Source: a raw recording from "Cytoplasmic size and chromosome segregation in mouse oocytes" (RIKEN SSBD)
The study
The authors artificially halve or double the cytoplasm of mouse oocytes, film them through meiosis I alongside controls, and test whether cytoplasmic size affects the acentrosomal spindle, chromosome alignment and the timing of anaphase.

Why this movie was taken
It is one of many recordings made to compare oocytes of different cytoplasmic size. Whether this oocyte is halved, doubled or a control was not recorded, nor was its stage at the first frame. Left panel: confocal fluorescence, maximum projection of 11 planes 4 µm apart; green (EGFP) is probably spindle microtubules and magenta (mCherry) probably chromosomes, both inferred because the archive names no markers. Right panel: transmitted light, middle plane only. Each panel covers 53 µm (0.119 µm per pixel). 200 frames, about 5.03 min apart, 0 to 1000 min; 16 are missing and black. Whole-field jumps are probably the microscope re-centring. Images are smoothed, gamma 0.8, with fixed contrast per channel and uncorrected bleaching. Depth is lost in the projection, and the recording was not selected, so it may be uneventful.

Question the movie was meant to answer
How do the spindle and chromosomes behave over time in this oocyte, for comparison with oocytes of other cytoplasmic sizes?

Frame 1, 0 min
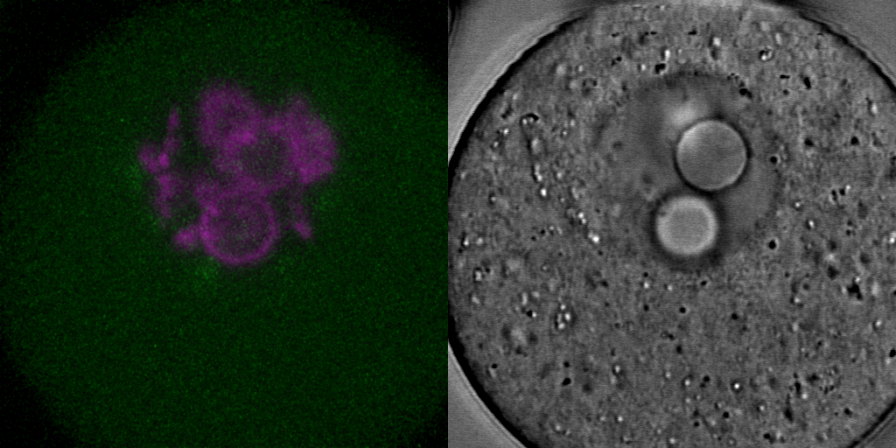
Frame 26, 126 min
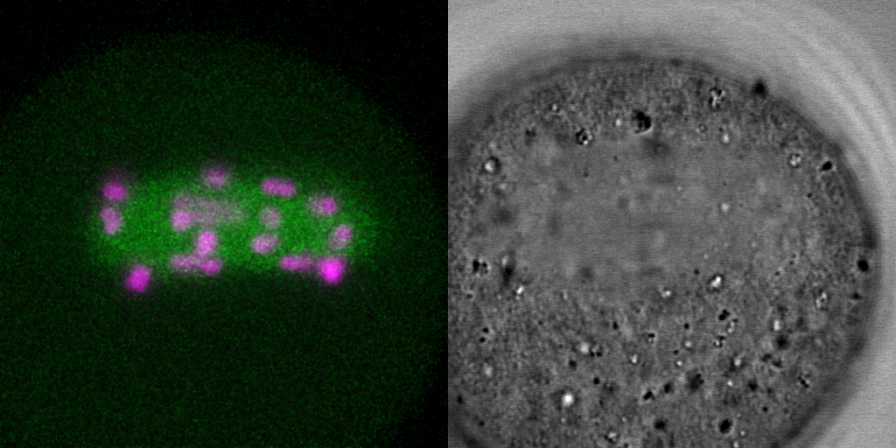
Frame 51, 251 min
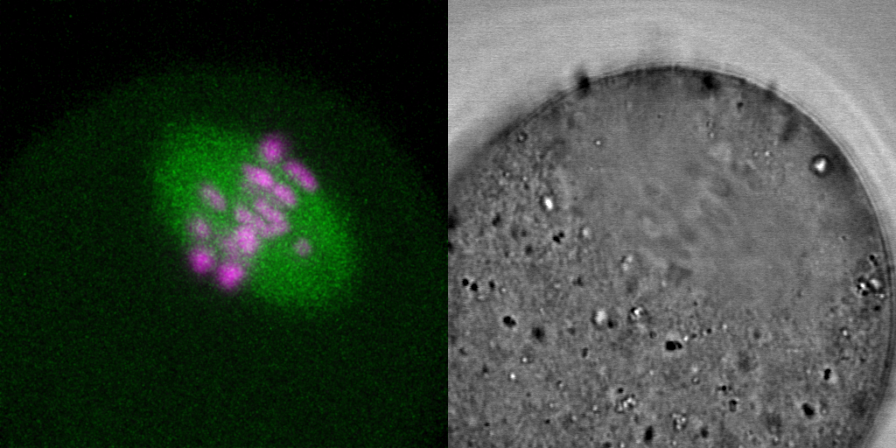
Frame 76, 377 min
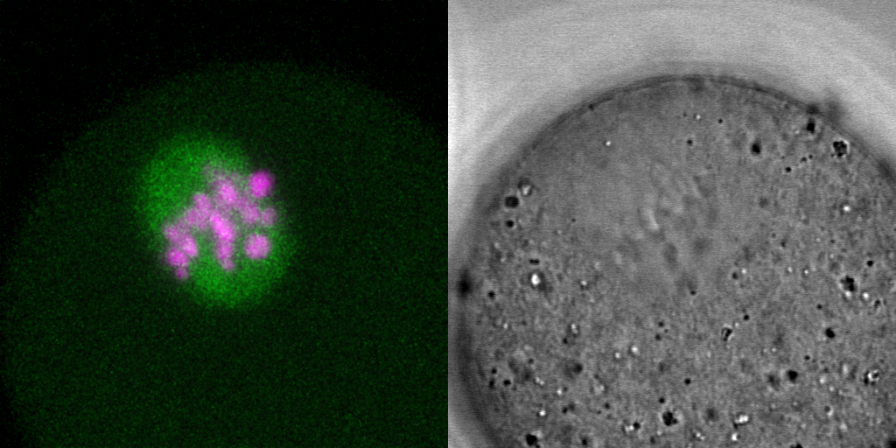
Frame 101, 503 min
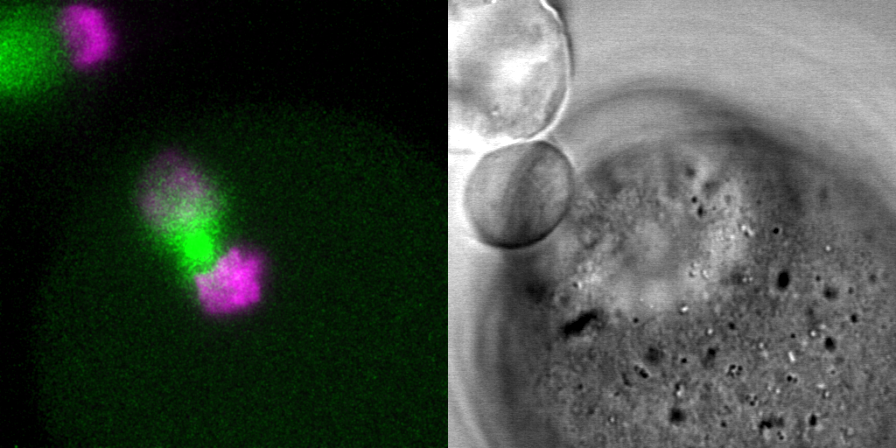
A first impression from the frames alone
Spindle overshoots while bivalents are scattered, then shortens as they gather at the equator. Seen: the spindle lengthens to about 35 µm by 126 min and 37 µm by 141–151 min, roughly 60% of an oocyte 57–61 µm wide. Bivalents then lie along its whole length, including both ends. It shortens to about 30 µm as the band forms (251–281 min) and measures about 25 µm at 417 min with the plate edge-on. Known: kinesin-5 sliding elongates acentrosomal spindles in mouse oocytes. Inference: tension through bi-oriented bivalents may counter this sliding, so length could report attachment. Sampled frames from three other recordings did not exceed about 30 µm, one of them a similar-sized oocyte.

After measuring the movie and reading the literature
Egg spindle overstretches early, then shortens and widens
In one of four filmed mouse egg cells, the chromosome-separating spindle stretched to about 34 µm while its chromosomes lay scattered from end to end, and over the next hours it shortened by about a third and widened as the chromosomes gathered at its middle; the cause was not tested.

The cause could not be tested: these movies carry no attachment, tension or motor marker, the z-stacks are projected, and the oocyte's size group is not recorded. What follows is a description of one oocyte of four, with partial support from a second.

A mouse oocyte normally begins meiosis I with a ball of microtubules that slowly lengthens while chromosomes stay near its middle. Here the nucleus broke down by about 25 min, and 40–60 min later the spindle was already long with bivalents along it. It averaged 33.9 µm at frames 26–30, with chromosomes spanning 86% of its length, then fell to 25.2 µm by frames 51–57 and 20.9 µm by 76–84, while widening from 12 to 15 µm.

Could projection have made this? Not the main event: a projection cannot exaggerate the peak, and eleven later edge-on frames allow at most 28.8 µm early and about 24 µm late, if the plate is perpendicular to the axis. Averaging and missing frames do not produce it either. Fading signal is unlikely, since width rose as length fell, although integrated green did drop.

In the other oocytes projection matters. L2 shows the early burst, 30 µm with scattered chromosomes, but its later shortening is not established. L31 shows no demonstrable fall. L7 shows none, perhaps because it was seen end-on. So the whole pattern is 1 of 4 and the early part 2 of 4.

The idea that kinetochore tension restrains sliding gets mixed support. Gathering began before shortening in the main movie, but the size of that lead depends on the end point chosen. Against it, length kept falling after chromosomes had gathered; in L31 chromosomes gathered at steady length; length and spread correlate in the main movie (0.71) but not in the other three (−0.20, −0.37, 0.09); and fast fluctuations do not correlate. An independent maturation of the spindle is practically as likely.

In print the pattern is an induced phenotype: oocytes overexpressing HSET form 36 µm bipolar spindles at 1.5 h, with chromosomes pole to pole, and later shorten. That stable attachments restrain elongation is also already proposed. A 34 µm spindle is within published control values. What is left as new is a single oocyte, with no recorded motor manipulation, that over-elongates, then shortens, widens and apparently aligns its chromosomes before anaphase. The source paper could not be opened. Modest interest; worth a check in the original 3D stacks across all size groups.

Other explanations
1) Time-dependent spindle maturation (pole/MTOC reorganisation, motor balance, turnover) parallel to congression: about 42%, practically level with the best account. For: shortening continues after gathering; gathering without shortening in L31. Against: the two are close in time in the main movie. Not separable without perturbation.
2) Projection or tilt only: under 5% for the main movie, subject to the plate being perpendicular to the axis; fully open for L2 and L31.
3) Fading green signal pulling the edge in: about 4%. Against: width rose as length fell, the trend holds at three thresholds, cytoplasm level hardly changed. Integrated spindle green did fall by about 18% from peak.
4) Cytoplasm-size or manipulation effect, or marker expression: may underlie either of the first two; untestable, group and marker dose not recorded. Oocytes of similar fitted size differed, but the fits are uncertain.
5) Starting chromatin layout: the two elongators began with chromatin around several nucleolus-like rings or split clusters; four cells, noticed afterwards, a lead only.

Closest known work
PMC5797964 (Bennabi 2018, opened): nearest. Same: bipolar and extraordinarily long spindle (mean 36 µm, maximum 54) at NEBD+1h30, chromosomes scattered pole to pole, progressive shortening to control length by NEBD+7h. Differs: induced by HSET overexpression, spindles thinner, 40% with unaligned chromosomes; its controls go 26 → 33 µm. Left as new: one oocyte with no recorded motor manipulation doing this, widening as it shortens, with chromosomes apparently aligned.
PMC12214816 (MPS1, opened): says stable attachments prevent excessive elongation and NDC80-9D spindles over-elongate, confirming Courtois 2021 (PMC8024892, not available; known only by title and this citation). Essentially the first reader's inference, already published from perturbations.
PMC12457643 (Kif11, opened): control aspect ratio rises progressively, unlike this oocyte.
PMC7253481 (Prc1/Ndc80, opened): slow kinetochore-dependent bipolarization; no overshoot in passages read.
PMC7341875 (Nampt, opened): control spindles 33.6 µm when first bipolar, so 34 µm alone is not abnormal.

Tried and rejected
Bivalent stretch as tension proxy: 1–11 separable objects per frame, no usable trend. Frame-to-frame coupling of length and chromosome spread: −0.06 main, −0.20 L31, −0.13 L2, 0.24 L7. Coupling of slow trends outside the main movie: −0.20, −0.37, 0.09 (end-on views weaken these). A 30 min lead of gathering over shortening: kept only as suggestive, since it depends on the end point. L2 as a repeat of the shortening: withdrawn, since 28.4 ± 2.1 µm mean peak overlaps the 27.3 µm bound from one frame. Tilt as the cause in main: rejected. Cell-size dependence: circle fits ranged 44–68 µm within L7, unusable.

